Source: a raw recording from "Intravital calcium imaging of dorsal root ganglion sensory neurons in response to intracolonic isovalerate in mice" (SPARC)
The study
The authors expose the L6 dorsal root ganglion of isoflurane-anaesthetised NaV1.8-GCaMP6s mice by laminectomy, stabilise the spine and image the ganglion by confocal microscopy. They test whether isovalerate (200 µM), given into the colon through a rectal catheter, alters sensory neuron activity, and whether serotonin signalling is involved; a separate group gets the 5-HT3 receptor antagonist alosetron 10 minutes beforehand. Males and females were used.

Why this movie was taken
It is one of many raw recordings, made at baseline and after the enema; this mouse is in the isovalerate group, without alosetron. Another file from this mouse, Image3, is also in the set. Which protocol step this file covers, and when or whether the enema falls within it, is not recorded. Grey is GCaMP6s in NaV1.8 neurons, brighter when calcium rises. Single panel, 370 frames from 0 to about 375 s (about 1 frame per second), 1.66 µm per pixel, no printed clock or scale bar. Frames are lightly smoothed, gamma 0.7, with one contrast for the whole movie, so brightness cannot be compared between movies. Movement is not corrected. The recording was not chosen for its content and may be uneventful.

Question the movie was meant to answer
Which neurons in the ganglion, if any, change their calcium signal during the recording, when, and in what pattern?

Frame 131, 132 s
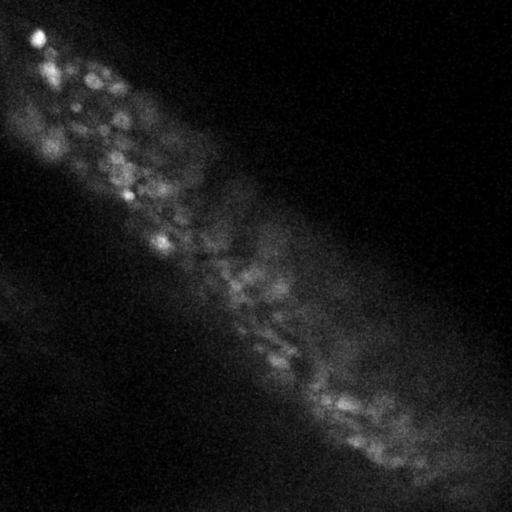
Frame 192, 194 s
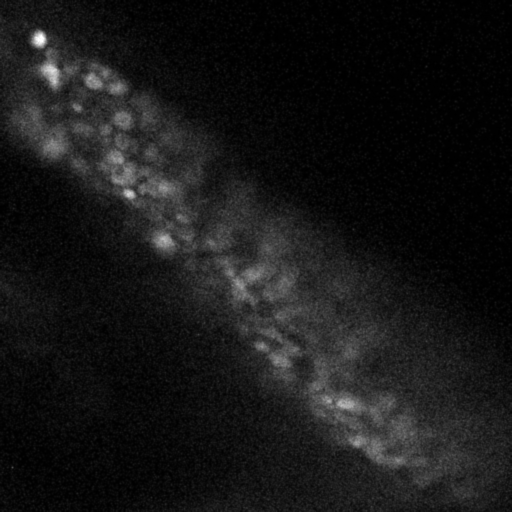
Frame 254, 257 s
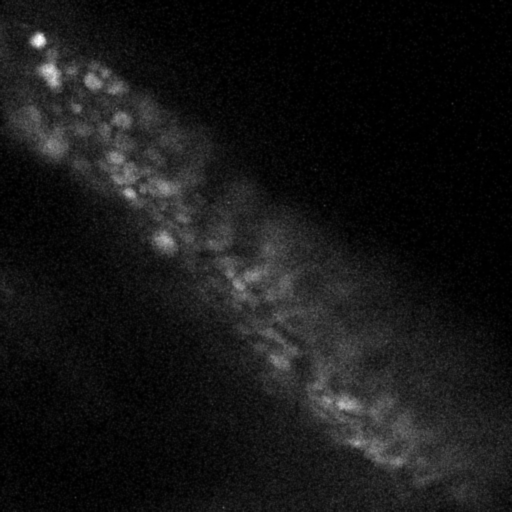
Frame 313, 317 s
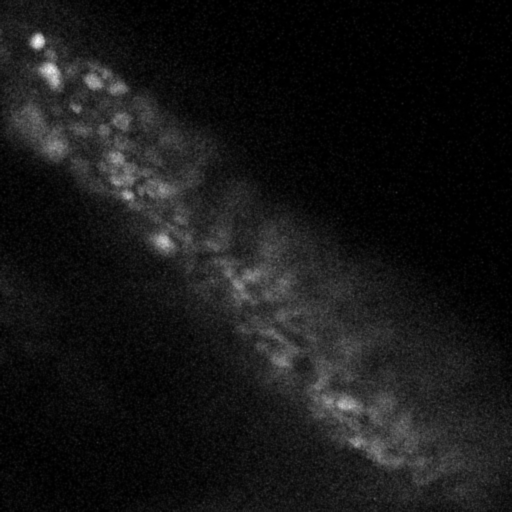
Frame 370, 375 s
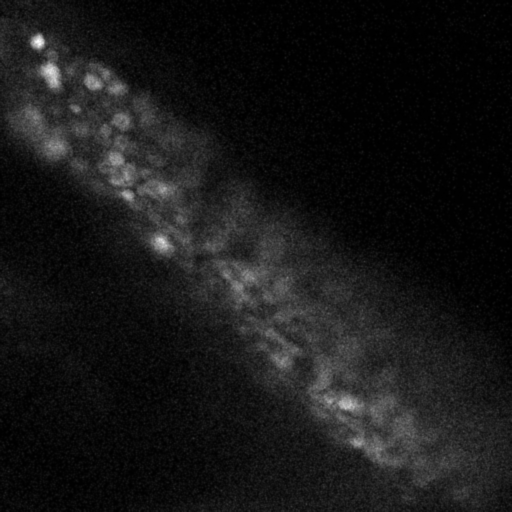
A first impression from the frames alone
The leading neuron becomes silent for over three minutes after its longest discharge. Seen: it produces about six transients before 132 s, although none between about 92 and 132 s, then one prolonged rise, then none from about 180 s to the end. At its earlier average rate eight or nine would be expected. Other neurons keep firing. Established: C-fibre neurons can become less excitable after intense firing, through slow sodium channel inactivation, pump current or slow afterhyperpolarisation. Inference: either such a change or withdrawal of its peripheral input could explain the silence.

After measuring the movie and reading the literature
A neuron falls quiet after its longest discharge
One spinal sensory neuron really is silent for over three minutes after its biggest discharge, but no test of its excitability exists, and in another recording of the same mouse this cell fired again within seconds of similarly heavy discharges, so exhaustion is unlikely and loss of its drive is the better, though unproven, guess.

The silence is real, in one cell. After registration, the neuron at (290,348) gives five large and three or four small transients before 132 s, one discharge of about 40 s, and then nothing above 8% of full size from about 180 s to the end. Its resting brightness, local sharpness and position hardly change, and a neighbour 30 pixels away in the same plane fires eight more times. Part of the apparent 'prolonged rise' belongs to a second, touching cell active at about 136-151 s; this alters the shape of the discharge, not the silence. The cell was early in the event but not strictly first.

The cause is untested: no stimulus, nerve block or enema time is available. The first reader offered reduced excitability or withdrawal of input. The best available comparison is the same cell in Image3 from the same mouse, recognisable by shape and neighbours. After three heavy discharges there (about 95, 33 and 18 frames) it fired again within 7, 24 and 5 frames, although a fourth was followed by an 81-frame pause. Later it made only two events in 200 frames; at that rate an empty 195 s has probability 0.14-0.26. The expectation of eight or nine events assumes a constant rate that this cell does not have.

Withdrawal of drive fits somewhat better. In the main movie 39 of 91 distant ROIs rise with the cell, against 0.5 by chance, and their mean subsides as it stops; six ROIs picked independently in Image3 join the same burst. Several facts weigh against this. The 39 were selected for their correlation, several rhythmic ones keep firing, and most were just as quiet beforehand. The neuron also fired several times without them, and those events vanish too. In Image3 only 9 of 126 ROIs pass, and two of its discharges had little company. Pooled over six movies, long discharges are more often followed by long silence (8/31) than short events (44/409), p = 0.02, though the ROIs are not independent. A change in excitability, and plain rate drift, therefore both stay open.

Nerve lidocaine has been shown to silence spontaneous DRG transients of this kind (PMC11017743), and activity-dependent limits on C-fibre firing are established (PMC5012686). What is left as new is one anecdote. The record does not mention it; the probable source paper could not be opened. Electrical stimulation of the axon during such a silence would settle it.

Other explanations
1. Chance or slow switching between high- and low-rate states, with no cause in the discharge; about 28%. For: after frame 234 of Image3 there were only 2 events in 200 frames, at which rate an empty 195 s has probability 0.14-0.26; a 39-frame gap already before the discharge; the cell at (417,461) faded after about 90 s without a later discharge. Against: the silence begins exactly as the discharge and population event end.
2. Activity-dependent fall in excitability (slow sodium-channel inactivation, pump current, slow AHP, conduction block); about 18%. For: timing; largest 45-frame area is here (125 against 113 in Image3, saturated and with separate display contrast); the 81-frame pause after a discharge in Image3; the pooled excess 8/31 against 44/409; loss of cohort-independent events. Against: quick resumption after 3 heavy discharges of the same cell; duration against next gap rho = -0.05 in Image3 and -0.33 here, n = 7-8, too few to exclude an effect; the other 3 of 4 qualifying long discharges in this movie were followed by events in 6-8 frames.
3. Focus loss, drift, bleaching or masking by B; under 2%: rejected by resting F, sharpness, unmixing and the firing neighbour.
4. Damage or depolarisation block; under 2%: resting F returned to baseline.

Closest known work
Nearest opened: PMC11017743 (passages): in vivo GCaMP6s imaging of spontaneous activity in mouse L4 DRG; lidocaine on the nerve silenced spontaneous transients, showing that they are generated peripherally. Same: spontaneous soma transients that stop when input stops, and indicator saturation at low firing rates. Differs: somatic L4, inflammation, imposed block. Left as new: only one anecdotal spontaneous silence after a discharge in an L6 NaV1.8 neuron, without a mechanism.
PMC5012686 (passages): human C-fibre microneurography; activity-dependent slowing, linked to sodium-channel slow inactivation and sodium loading, limits longer-lasting or high-frequency discharge and may even block conduction. Same: the fatigue mechanism proposed. Differs: electrically tested human fibres; no spontaneous silence in DRG. It cites Blair and Bean 2003 on TTX-resistant slow inactivation (not opened).
PMC13257258 (passages): review describing the likely source study; population percentages only.
PMC6513768 (searched within): optical recording of colorectal afferents ex vivo; the search returned only reference-list entries.
PMC6625980 and PMC5106201: DRG GCaMP imaging, seen in search only.

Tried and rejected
Drift, focus, bleaching: measured and rejected. Blended cell: found and unmixed; it changes the shape of the discharge but not the silence. Steady-rate Poisson expectation: computed, then judged misleading because the same cell shows low-rate epochs in Image3. Discharge duration or area predicting the next pause: no relation, too few events to be decisive. Pooled long-versus-short comparison: a weak excess, non-independent; it goes against my reading and is kept. A first processing run of the other movies gave no output and an indexing error stopped; both were redone. Output for two movies was truncated; a check reports all six.

